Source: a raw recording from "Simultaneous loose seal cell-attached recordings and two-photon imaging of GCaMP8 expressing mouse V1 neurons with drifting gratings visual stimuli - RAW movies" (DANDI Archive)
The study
Layer 2/3 neurons of mouse primary visual cortex express jGCaMP8 calcium sensors by AAV injection (synapsin promoter). Two-photon imaging is combined with loose-seal, cell-attached recording of one neuron's action potentials, to test how quickly and reliably fluorescence reports them.

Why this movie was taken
It is one of many such recordings, not selected for its content. A lightly anaesthetised mouse expresses jGCaMP8f, which brightens as calcium rises. Depth is about 103 µm. The pipette-recorded cell, a putative pyramidal neuron, is about 37% from the left and 33% from the top of each panel. Top: fluorescence, fixed contrast, gamma 0.75. Bottom: dF/F against each pixel's 25th percentile in this clip, -13.7% (black) to +105.9% (white), dim pixels damped. Full-field gratings drift at 1.8-3.8 s (315 deg), 5.8-7.8 (135), 9.8-11.8 (135), 13.8-15.8 (360), 17.8-19.8 (45), 21.8-23.8 (90), 25.8-27.8 (270) and 29.8-31.8 (315). Acquired at 122 Hz, 20 raw frames averaged per frame: 201 frames, about 0.16 s apart, 0-32.8 s; faster changes are blurred. Pixels 0.39 µm; spatially smoothed; no motion or bleaching correction. Spikes are not shown in the frames.

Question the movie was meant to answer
Does fluorescence in the recorded neuron, other cell bodies and neuropil change during the clip, and how does any change relate in time to the gratings and the recorded neuron's action potentials?

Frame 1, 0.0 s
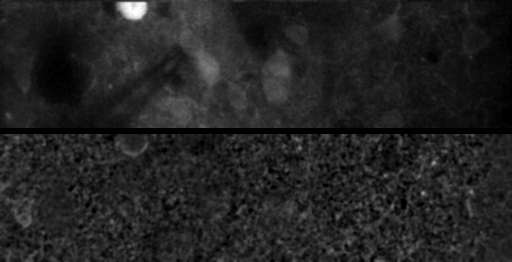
Layer 2/3 of visual cortex is in a mostly quiet, unstimulated state here, 1.8 s before the first grating. Excitatory and inhibitory neurons sit in a neuropil of dendrites, axons and synapses. When a neuron spikes, voltage-gated channels admit calcium, which binds the calmodulin part of jGCaMP8f and brightens it; buffering and extrusion then dim it again. Gratings should drive cells according to their orientation and direction preferences, while the pipette tests how faithfully fluorescence follows one cell's spikes.

At rest, somata differ in jGCaMP8f brightness, which reflects expression and resting calcium as well as activity. One soma is extremely bright and evenly filled, perhaps an overexpressing cell with sensor in its nucleus. The recorded neuron is a modest, dim body at the end of a dark oblique band that is probably the pipette or its shadow. The large unlabelled oval is probably a blood vessel.

Relative to its own baseline, the recorded neuron shows no clear calcium rise. A soma beside the vessel is mildly raised, and a few puncta and a short process on the opposite side may be spontaneously active neurites, though noise is high there. The crescent on the brightest cell could be slight tissue movement.

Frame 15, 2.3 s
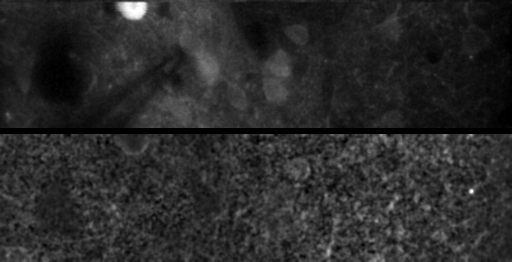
Half a second into the first grating (315°), calcium rises diffusely in the neuropil on the side away from the vessel, to about 14% over baseline, with a ring-like rise of about 22% in the small soma above the touching pair. At 2.0 s, 0.2 s after onset, the tissue was quiet, so the timing fits synaptic and dendritic drive from the stimulus. The evidence is weak so far: that soma also rose slightly at 1.1 s, before any grating.

Several cells were already active without a stimulus. The upper of the paired somata fired first: calcium appeared at one edge at 0.2-0.3 s, filled the body to about 24% at 0.5 s and was largely cleared by 0.8 s, as a brief spike burst would produce. The elongated soma beside the vessel rose to about 32% at 1.6 s and is back near its starting level now, again a short transient. Fine processes fired too, straight segments at 0.3 s and beaded, winding ones at 1.1 s, probably spikes in axons or local dendritic calcium entry. A thin process below and beside the pair brightened at 0.8 s and again now, alongside a single intense punctum, perhaps a bouton or spine.

The recorded neuron shows no clear rise.

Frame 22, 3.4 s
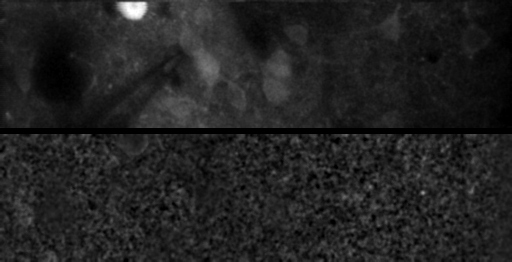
The population response turns out to be brief: neuropil calcium on the side away from the vessel peaks near 24% about 0.7 s into the grating, at 2.5 s, is already falling at 2.6 s and is near baseline by 3.0 s, with the stimulus still on. At the peak, a branching process, several puncta, the straight process beyond the paired somata and the small ring-like soma rise together, suggesting a shared volley of synaptic input and spiking. Its early end could reflect adaptation, inhibition or a spontaneous network event that happened to fall within the grating. The tissue holds still through the volley, so the rise is probably calcium rather than a change of focal plane.

Single compartments then act independently. The earlier intense punctum fades after 2.6 s, while another lights by 3.0 s and decays through 3.4 s, probably a bouton or spine clearing calcium. An elongated soma beside the vessel rises faintly around 3.1 s. The recorded neuron still shows no clear rise.

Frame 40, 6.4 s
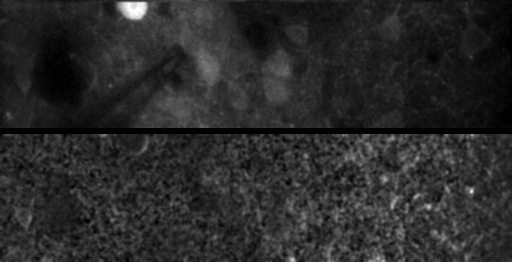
The second grating (135°, the first one's orientation drifting the opposite way) is followed by another diffuse calcium rise in the neuropil away from the vessel, beginning by 6.2 s and reaching about 15% at 6.4 s, 0.6 s after onset. The tissue was quiet at 5.9 s, so the delay resembles that of the first response and strengthens the case for stimulus-driven input. Short curved neurites and several puncta brighten too, probably axonal or dendritic segments. The somata lose contrast mainly because the neuropil around them has brightened, since the tissue itself stays in place.

Between gratings, single elements fired alone. The upper paired soma rose modestly at 4.1-4.3 s, a second brief transient in that cell. At 4.9 s one long segment and a branched piece farther along lit strongly, and both were gone by 5.4 s, probably a spontaneous spike burst or local dendritic event, its middle perhaps out of plane.

The punctum noted at 3.4 s had not simply decayed: it was bright again at 3.8-3.9 s, suggesting renewed activity, then faded. The elongated soma beside the vessel peaked near 28% at 3.8 s, settled, and is mildly raised again now. The recorded neuron shows no clear rise.

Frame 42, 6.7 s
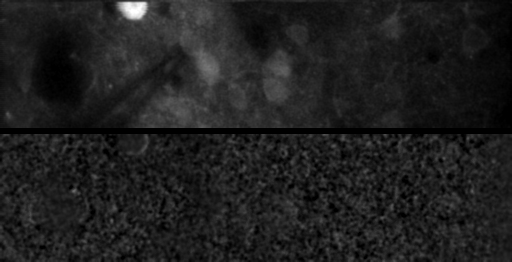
The second neuropil response ends as abruptly as the first: calcium away from the vessel has largely fallen by 6.6 s and is at baseline by 6.7 s, although the 135° grating runs to 7.8 s. The curved neurites go dark within one step, while one intense punctum remains at 6.6 s and is gone by 6.7 s. jGCaMP8f releases calcium quickly, so this probably reflects a short volley followed by clearance, with adaptation or inhibition limiting later input.

The somata regain crisp outlines as the signal disappears, which is what a dimming surround would produce: sensor-filled cell bodies stand out again once the neuropil between them is quiet. The tissue does not measurably shift at the start or end of the response, so displacement is an unlikely cause of the diffuse rise. The elongated soma beside the vessel fades in step, perhaps partly because it lies in the same active neuropil.

The recorded neuron's round body is clearer without a dF/F rise, so it did not share the volley; a faint patch beside it at 6.6 s was separate.

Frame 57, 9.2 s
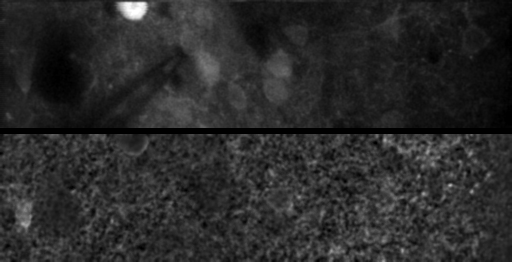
Diffuse calcium has risen again in the neuropil away from the vessel, to about 13%, this time 1.4 s after the second grating ended and before the third begins. A weaker rise of about 7% ran from 8.0 to 8.5 s, starting 0.2 s after the grating ended, and had subsided by 8.7 s. The earlier one could be an offset response; the one now is probably spontaneous synchronous input, as is common in lightly anaesthetised cortex. Rises outside the stimuli mean that one falling within a grating is not by itself proof of visual drive. The tissue holds still, so displacement does not explain them.

Several separate puncta are bright now, one of them also at 8.4 s but not at 8.9 s, so boutons or spines were probably active repeatedly. The upper paired soma showed a brief patch at 8.4 s.

The elongated soma beside the vessel is raised by about 20% from 7.0 s, weakens around 8.5 s and is strong again from 9.0 s. It rose at 7.0 s while the neuropil was quiet, which favours its own spiking over shared input. The recorded neuron shows no clear rise.

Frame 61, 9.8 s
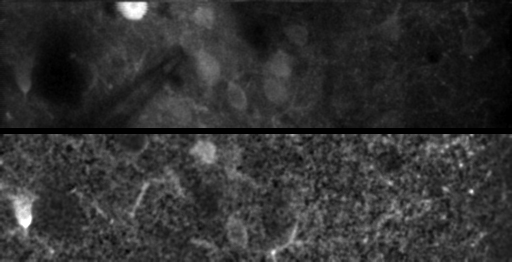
Several layer 2/3 neurons raise calcium together just before the third grating. Because this begins by 9.2-9.5 s and the stimulus starts only at 9.8 s, it is probably a spontaneous network event; neuropil away from the vessel climbs with it to about 18%. The elongated soma beside the vessel leads, from about 35% at 9.2 s to 87% at 9.8 s, and by 9.5 s a process lights from its tapered end; soma and neurite rising together favour its own spiking. A soma near the recorded neuron follows, faint at 9.3 s and reaching about 53% at 9.8 s, while a patch beside it peaks at 9.7 s and weakens.

At 9.7-9.8 s a small oval soma between the pipette side and the paired somata brightens by about 25%, with the signal ring-like as expected for cytosolic sensor. A branched process near the paired somata lights, and at 9.8 s a straight neurite appears near the pipette. The larger oval cell touching the recorded neuron does not take part.

The tissue stays in place throughout, so these are probably calcium signals in cells and neurites already in the plane. The recorded neuron's body shows no rise beyond its bright surround.

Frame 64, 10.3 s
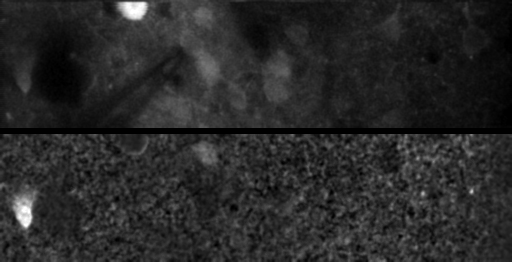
The burst of activity before the third grating is subsiding, and the first 0.5 s of that grating (135°) brings no new diffuse calcium rise in the neuropil: it falls from about 18% at 9.8 s to 9% at 10.3 s. A volley so soon after a spontaneous one may have met a depressed or inhibited network, or been hidden in its decay. The neurite near the pipette and the branched process by the paired somata are dark by 10.0 s, and the small oval soma between them fades through 10.2 s. The soma near the recorded neuron dims more gradually, from about 53% to 30% by 10.3 s, as expected if a larger cell body clears calcium more slowly than thin processes.

The elongated soma beside the vessel stays strongly raised while the process at its tapered end fades by 10.2 s. Fast jGCaMP8f should decay well within this time, so the cell probably keeps spiking. One distant punctum also persists.

The recorded neuron shows no clear rise.

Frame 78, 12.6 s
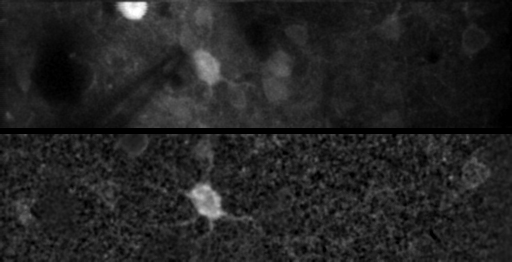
The oval neuron below the recorded cell fires strongly 0.7-0.8 s after the third grating ends. Its soma is near baseline at 12.3 s, raised by about 15% at 12.5 s and reaches about 54% at 12.6 s, when several dendrites also fill with calcium. A somatic spike burst with action potentials back-propagating into the dendrites would explain this. The signal is weaker in the soma's centre, as expected if sensor is largely excluded from the nucleus. The timing allows an offset response or spontaneous firing. A distant ring-like soma rises more weakly in the same view, after neurites near it lit at 12.3 s.

The elongated soma beside the vessel peaks at about 137% at 10.8 s, then declines steadily to a faint remnant by 12.6 s. It rose before the grating and fell during it, which argues against simple stimulus drive; waning firing could explain it. A cluster of puncta, active around 10.7-11.5 s, also quiets.

The recorded neuron, close to the firing cell, shows no clear rise, although the pipette recorded single action potentials at 11.3 and 12.5 s. One spike is therefore lost here in the 0.16 s averaging, the noise and the surrounding neuropil.

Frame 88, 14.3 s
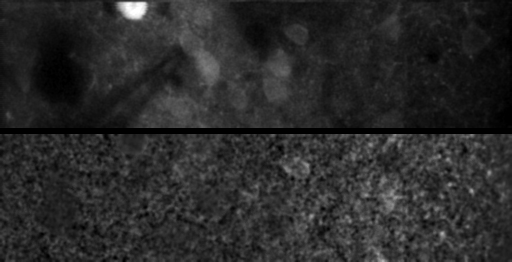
The recorded neuron gives its first detectable calcium transient at 13.3 s. Its soma rises about 14% above the surrounding tissue for one step and has mostly cleared by 13.4 s, just after the pipette registered three action potentials at 13.2 s. This falls between gratings, so the spikes were probably spontaneous. A single spike at 14.2 s leaves no rise distinguishable from the neuropil.

The oval neuron's burst was short. Its dendrites are dark by 12.8 s and its soma falls from 54% to about 10% by 13.1 s, so spiking probably stopped soon after 12.6 s and jGCaMP8f followed calcium clearance. The distant ring-like soma also falls by 13.0 s. A local neuropil patch on the side away from the vessel lights at 13.0 s and is gone by 13.1 s; the neuropil then stays quiet through 13.9 s.

Neuropil calcium away from the vessel starts up at 14.1 s and reaches about 15% at 14.3 s, 0.5 s into the fourth grating (360°), with scattered puncta and a ring-like rise of about 23% in the small soma above the touching pair. The similar delay to the first two gratings supports visual drive, although the third grating, arriving during a spontaneous event, brought no such rise. The tissue does not shift.

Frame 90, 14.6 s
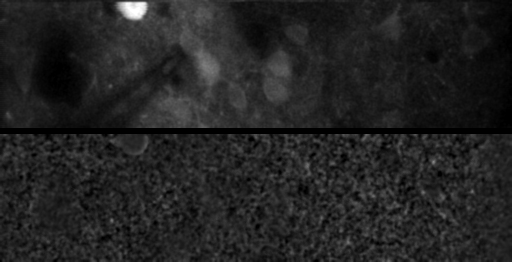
The population rise during the fourth grating ends almost as soon as it appeared: neuropil calcium away from the vessel has fallen by half at 14.4 s and is near baseline by 14.6 s, only 0.8 s into a stimulus that runs to 15.8 s. The first two gratings showed the same early end, consistent with a brief onset volley followed by inhibition or adaptation, and jGCaMP8f is fast enough to follow it.

The small ring-like soma decays alongside, from about 23% at 14.3 s to 11% at 14.4 s and 8% at 14.6 s. A cell body that joined the volley with a little spiking, or that sits in active neuropil, would behave this way. The oval neuron's outline returns without a dF/F rise because the neuropil around it has dimmed; the tissue itself does not measurably move.

A few puncta and a thin distant neurite stand out faintly, probably through weak activity. The recorded neuron shows no clear rise.

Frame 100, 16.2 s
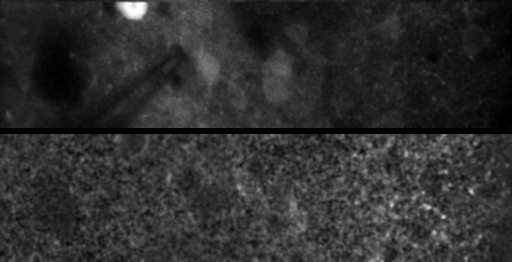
Neuropil calcium away from the vessel rises again from 16.1 s and reaches about 19% at 16.2 s, 0.4 s after the fourth grating ended. An offset response is possible, but the similar rise at 9.2 s between gratings makes spontaneous synchronous input at least as likely. Within the grating, the onset volley was followed by a second, smaller diffuse rise of about 11% at 15.1-15.3 s, with the small soma above the touching pair raised by about 15%; both had faded by 15.6 s, and the neuropil was quiet through 15.9 s. The network can therefore be re-engaged within one stimulus.

A short beaded process and several puncta light with the present rise, probably an axon with boutons or spiny dendrite. One distant punctum was already bright at 15.1-15.4 s, faded by 15.7 s and is bright again now, which suggests repeated local activity.

The recorded neuron, the oval cell below it and the distant triangular soma lose contrast because the tissue between them has brightened, while the cortex stays in place. The recorded neuron shows no clear rise, though the bright surround would make a small one harder to detect.

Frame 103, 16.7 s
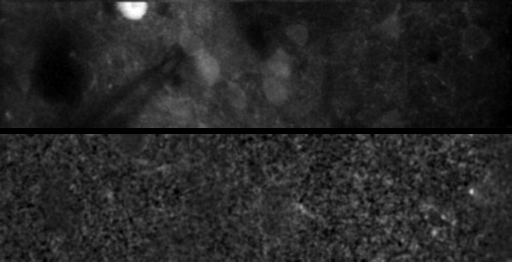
Neuropil calcium away from the vessel stays at about 20% through 16.6 s, drops to about 9% by 16.7 s, 0.9 s after the fourth grating ended, and is on its way to baseline. The input volley therefore lasted about 0.5 s, longer than the onset responses, then probably stopped abruptly, with jGCaMP8f following calcium clearance. The tissue holds still throughout, which supports a calcium origin. The recorded neuron's outline returns as the signal falls, as expected when its surround dims.

Fine processes keep separate timing. The beaded process holds its signal to 16.6 s and then dims, while one distant punctum, probably a bouton or spine, stays bright from 16.2 s. Thin neurites on the pipette side light only at 16.4 s, and a short process beside the paired somata appears at 16.7 s, through local activity. The recorded neuron shows no rise beyond its surround, and the pipette registered no spikes here.

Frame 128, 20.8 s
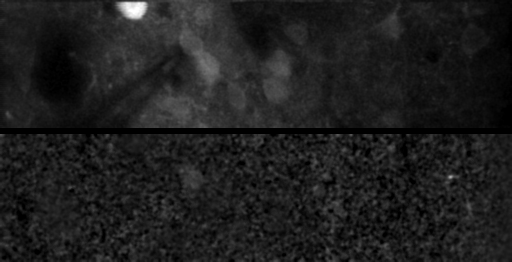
The recorded neuron fires its strongest burst of the clip so far, 1.3 s into the fifth grating (45°). The pipette registered eight action potentials at 19.1 s, and at 19.2 s the soma jumps from baseline to about 76%, with a bright rim, a darker nucleus and a lit apical stem. Several dendrites fill in the same step, one traceable for about 45 µm and a further segment on the same course beyond it, as back-propagating spikes opening voltage-gated calcium channels would produce. The dendrites are nearly dark by 19.4 s, while the soma falls to 46% then and 30% at 19.5 s, leaving a tail of about 11% at 20.3-20.5 s. No spikes were recorded from that burst until one at 20.6 s, so this tail is slow clearance or slow sensor unbinding rather than continued firing; in brain slices jGCaMP8f decays more slowly after trains than after single spikes [PMC12045362]. The single spike at 20.6 s adds about 5% at 20.7 s. A late preferred-orientation response is plausible, though one trial cannot exclude spontaneous firing.

Surrounding neuropil was quiet at 18.0 s, rose to about 11% at 18.4 s, 0.6 s after grating onset, and was back by 18.7 s, so the local volley preceded the recorded neuron's burst by 0.8 s. One distant punctum, probably a bouton or spine, is active from 20.2 s.

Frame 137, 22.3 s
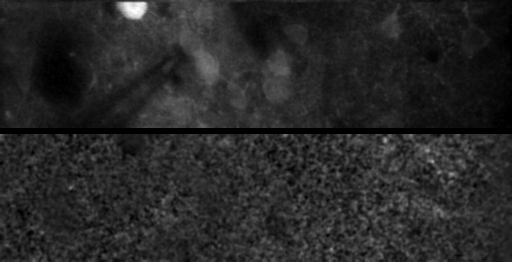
Neuropil calcium away from the vessel rises to about 9% at 22.3 s, 0.5 s into the sixth grating (90°), after staying quiet at 21.8 and 22.0 s. This is the fifth grating of six with a rise at about this delay, which makes a visually driven onset volley likely, although similar rises between gratings show that spontaneous input also occurs. Neuropil in mouse visual cortex is known to answer gratings more reliably than single cell bodies [PMC5519560]. A row of puncta lights too, probably boutons or spines along one process, and the triangular soma is mildly raised. The tissue stays in place.

The recorded neuron's calcium declines further before this, from about 10% at 21.0-21.3 s to 6% by 21.6 s. The pipette registered no spikes after the one at 20.6 s, so this long tail reflects slow calcium clearance or slow sensor unbinding, not continued firing. It gives no response to the new grating so far.

The distant punctum stays active through 22.0 s with fluctuating brightness, probably from repeated local calcium entry, and is weak at 22.3 s, near the end of the new row.

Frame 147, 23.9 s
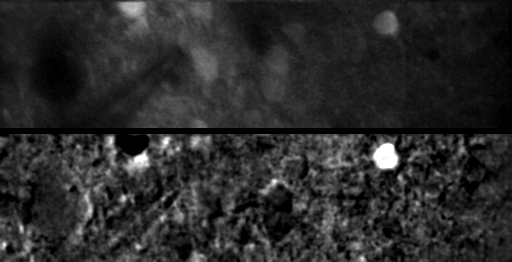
Activity builds across the field late in the sixth grating, and then the tissue moves. The onset neuropil rise did not end early this time: it held at about 6-9% and climbed to 15% by 23.6 s, on both sides of the pipette. The distant triangular soma reached about 33% by 23.5 s, with beaded processes and nearby puncta lit from 23.3 s, and the elongated soma beside the vessel reached a similar level at 23.6 s. The pipette registered three spikes of the recorded neuron at 23.3-23.6 s; its soma rose to about 18%, but most of that is shared with the surround, so the calcium signal of these spikes is only marginal. Such a shared build-up could be a rise in arousal that also triggers movement, though this is a guess.

Displacement begins at 23.8 s, as the grating ends, and peaks at 23.9 s with about 0.9 µm of lateral shift plus a change of focal plane, perhaps a twitch or deep breath. The brightest cell dims by about a third and shrinks while a patch appears beneath it, the paired somata blur and fine neurites vanish. Where the triangular soma was, a rounder, evenly bright body now saturates dF/F, probably a different section of the same or another cell; added spiking cannot be excluded. The recorded neuron's blurred body cannot be judged now.

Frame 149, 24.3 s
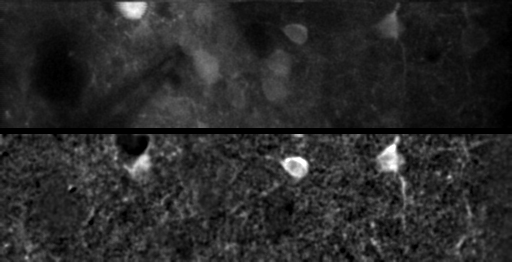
The cortex largely returns toward its former focal plane within one step. The distant triangular soma and its thin processes reappear at 24.1 s, where the rounded body had been. Its saturated signal at 23.9 s was therefore mostly displacement, probably another section of the same cell. The patch still lying under the brightest cell shows that the return is incomplete.

As focus recovers, the small soma above the touching pair brightens, modestly at 24.1 s and strongly by 24.3 s, about 0.5 s after the sixth grating ended. Its rim outshines its centre, as expected for largely cytosolic sensor, and a short process at its tapered end lights too. This probably reflects spiking, as an offset response or spontaneous firing, although continuing axial drift could contribute. The triangular soma stays raised while its descending process weakens, which fits faster clearance from a thin neurite or refocusing.

Diffuse neuropil is low. The recorded neuron shows no clear rise, but its body remains poorly defined.

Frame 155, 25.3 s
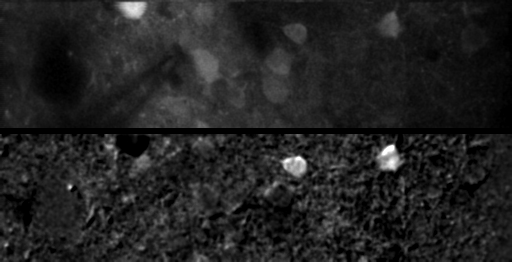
The small soma above the touching pair probably fires a burst between gratings. Calcium peaks at about 107% in its body at 24.4-24.6 s, and the process at its tapered end lights over a longer stretch at 24.4 s, as back-propagating spikes would produce. The process dims at 24.6 s and is gone by about 24.9 s, while the soma falls only gradually and is still at about 64% at 25.3 s. Thin neurites clear calcium faster than a cell body, but so long a somatic tail suggests residual axial displacement or some continued spiking.

A distant neurite also brightens at 24.4-24.6 s and fades by 24.9 s, perhaps through local or back-propagated activity. The triangular soma stays at 70-80% although its processes fade, and its apical stem turns darker than baseline. That points more to lasting displacement than to sustained firing. The tissue has not settled: after its quick partial return the cortex drifts away again, the brightest cell's deficit deepening from about 9% at 24.4 s to 18% at 25.3 s.

The recorded neuron regains a clearer outline without a calcium rise, and diffuse neuropil is back at baseline before the seventh grating.

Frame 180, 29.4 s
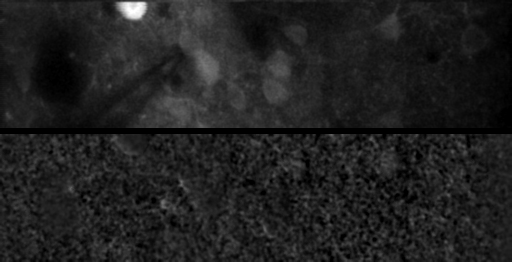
The cortex returns toward its former plane between 25.6 and 28 s, and calcium in most visible cells is near rest before the eighth grating. The brightest cell loses its deficit between 25.6 and 27.6 s, while the triangular soma and the small soma above the touching pair fade over the same period, with faint remnants at 29.4 s. This shared, slow recovery suggests that lasting displacement sustained much of both signals. The small soma's burst near 24.4 s remains plausible, because its rise and the process's quick decay were separate from this drift. A sideways offset of about 0.2 µm persists.

The seventh grating (270°) evokes no population response: neuropil away from the vessel stays within about 2% of baseline for its whole length, with no onset volley. This direction may drive the local input poorly, or the network may have been less excitable after the disturbance. Branched processes beside the brightest cell light at 27.1 s and are dark by 27.2 s, and a thin process beyond the paired somata lights at 28.0 s, just after the grating, and is dark by 28.7 s, probably local activity.

The recorded neuron shows no rise and fires no spikes; small bright edges beside the pipette are probably from the remaining displacement.

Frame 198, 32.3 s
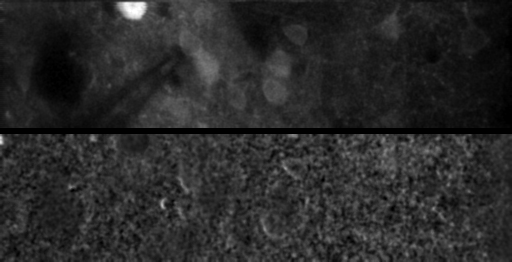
The eighth grating repeats the first one's direction (315°) without reproducing its neuropil response. Neuropil calcium away from the vessel is already up by 5% at 29.7 s and 7% at 29.8 s, before or at stimulus onset and too early for the earlier delay of about 0.5 s, so this is probably spontaneous input. It stays between about 1 and 6% through 31.8 s with no distinct volley, against 24% for the first presentation. The same stimulus is therefore not answered reliably, perhaps because network state differed.

The recorded neuron fired two spikes at 29.7 s and two at 31.9-32.2 s. Its soma rises about 6% above the surround at 29.7-29.8 s and about 5% at 32.0 and 32.3 s, barely above noise and partly confounded by bright edges from the lasting offset, so the sensor reports these spikes only marginally. Neither pair follows the onset of a grating.

The elongated soma beside the vessel rises modestly at 31.2-31.8 s, to about 25%, and fades by 32.3 s, probably from a little spiking late in the grating.

At 32.3 s, 0.5 s after the grating, diffuse neuropil is raised again, to about 10%, and the lower paired soma begins to brighten. The tissue shows no new shift.

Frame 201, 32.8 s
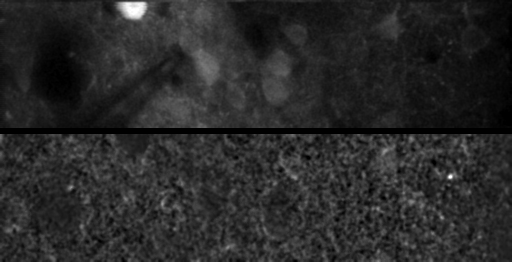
The clip ends with a modest population rise still running and two local events within it. Neuropil calcium away from the vessel stays at about 9-11% from 32.3 s to the end, after the eighth grating has stopped, so an offset response or spontaneous synchronous input is possible.

The lower paired soma rises to about 23% at 32.5 s, from 11% at 32.3 s, and falls to 10% at 32.6 s. A small spike-evoked transient would be that brief with jGCaMP8f. The signal is strongest along one edge, which may reflect sensor outside the nucleus, and the tissue does not move in that step, so displacement is a weak rival. A punctum beside the pair comes and goes in the same step.

A distant punctum lights at 32.6 s and strengthens at 32.8 s, at the site active between 20.2 and 22.0 s, which favours repeated calcium entry into one bouton or spine. The triangular soma is faintly raised, through weak activity or residual offset.

The recorded neuron shows no further clear rise. Across the clip its transients match its spike record: eight spikes gave the large one at 19.2 s, three spikes the small one at 13.3 s, and most single spikes or pairs were lost or marginal.

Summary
Layer 2/3 neurons integrate synaptic input and spike; voltage-gated channels then admit calcium, which brightens jGCaMP8f until buffering and extrusion clear it. Activity here was sparse. Neuropil calcium away from the vessel rose briefly about 0.4-0.7 s into the first, second, fourth, fifth and sixth gratings (2.3-2.5, 6.4, 14.3, 18.4 and 22.3 s), usually ending while the stimulus continued, as at 14.6 s. Similar rises came at other times (8.0-8.5, 9.2-9.8, 15.1-15.3, 16.1-16.6, 29.7-29.8 and 32.3-32.8 s).

Single cells kept their own timing. The upper paired soma fired at 0.5 s. The elongated soma beside the vessel was active from about 9.0 to 12 s, peaking at 10.8 s. The oval neuron filled its soma and dendrites at 12.6 s. The recorded neuron filled its soma and dendrites at 19.2 s. The small soma above the touching pair probably burst near 24.4 s.

The tissue moved sharply at 23.8-23.9 s and took about 4 s to return. Outside that period it held nearly still, so the neuropil rises are probably calcium.

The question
Yes, with limits. Fluorescence changed in all three compartments. The recorded neuron's large transient, about 76% at 19.2 s, followed eight spikes at 19.1 s, 1.3 s into the fifth grating (45°). Three spikes at 13.2 s, between gratings, gave about 14% above the surround at 13.3 s, and one spike at 20.6 s a small step on the tail. Single spikes at 11.3, 12.5 and 14.2 s gave no clear change; the three at 23.3-23.6 s and the pairs at 29.7 and 31.9-32.2 s were marginal. The 45° burst may be a late visual response, but one presentation cannot separate it from spontaneous firing.

Neuropil rose shortly after onset in five of eight gratings, more often than randomly placed times would predict, which supports visual drive. It was not reliable: the third grating fell on a spontaneous event, the seventh gave nothing and the eighth did not reproduce the first although both were 315°. The oval neuron (12.6 s) and elongated soma did not follow grating onsets.

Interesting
First, activity built up before the large movement: neuropil, the triangular and elongated somata and the recorded neuron's spiking all increased at 23.3-23.6 s, before displacement began at 23.8 s. Arousal from light anaesthesia could drive both, or the order could be chance. The order is fairly certain; its cause is unknown, and this is one event. Pupil, breathing and electromyogram recordings over many movements would test it.

Second, the elongated soma beside the vessel brightened before the third grating, from about 7.0 s while the neuropil was quiet, and stayed raised for seconds. It may be a neuron with sustained firing, perhaps an interneuron suppressed by some stimuli; slow drift is a lesser rival. I am moderately confident it was active and unsure of its type. Targeted patching with interneuron labels and volumetric imaging would test this.

Third, distant puncta differed in what they followed. One lit with most of the larger population rises (2.3-2.6, 6.4, 9.7-10.3 and 16.2-16.6 s), another alone at 20.2-22.0 s and again at 32.6-32.8 s. They may be boutons of distant axons or spines receiving input. Local calcium entry is likely, their identity uncertain. Sparse labelling with presynaptic or dendritic markers and glutamate imaging would distinguish them.

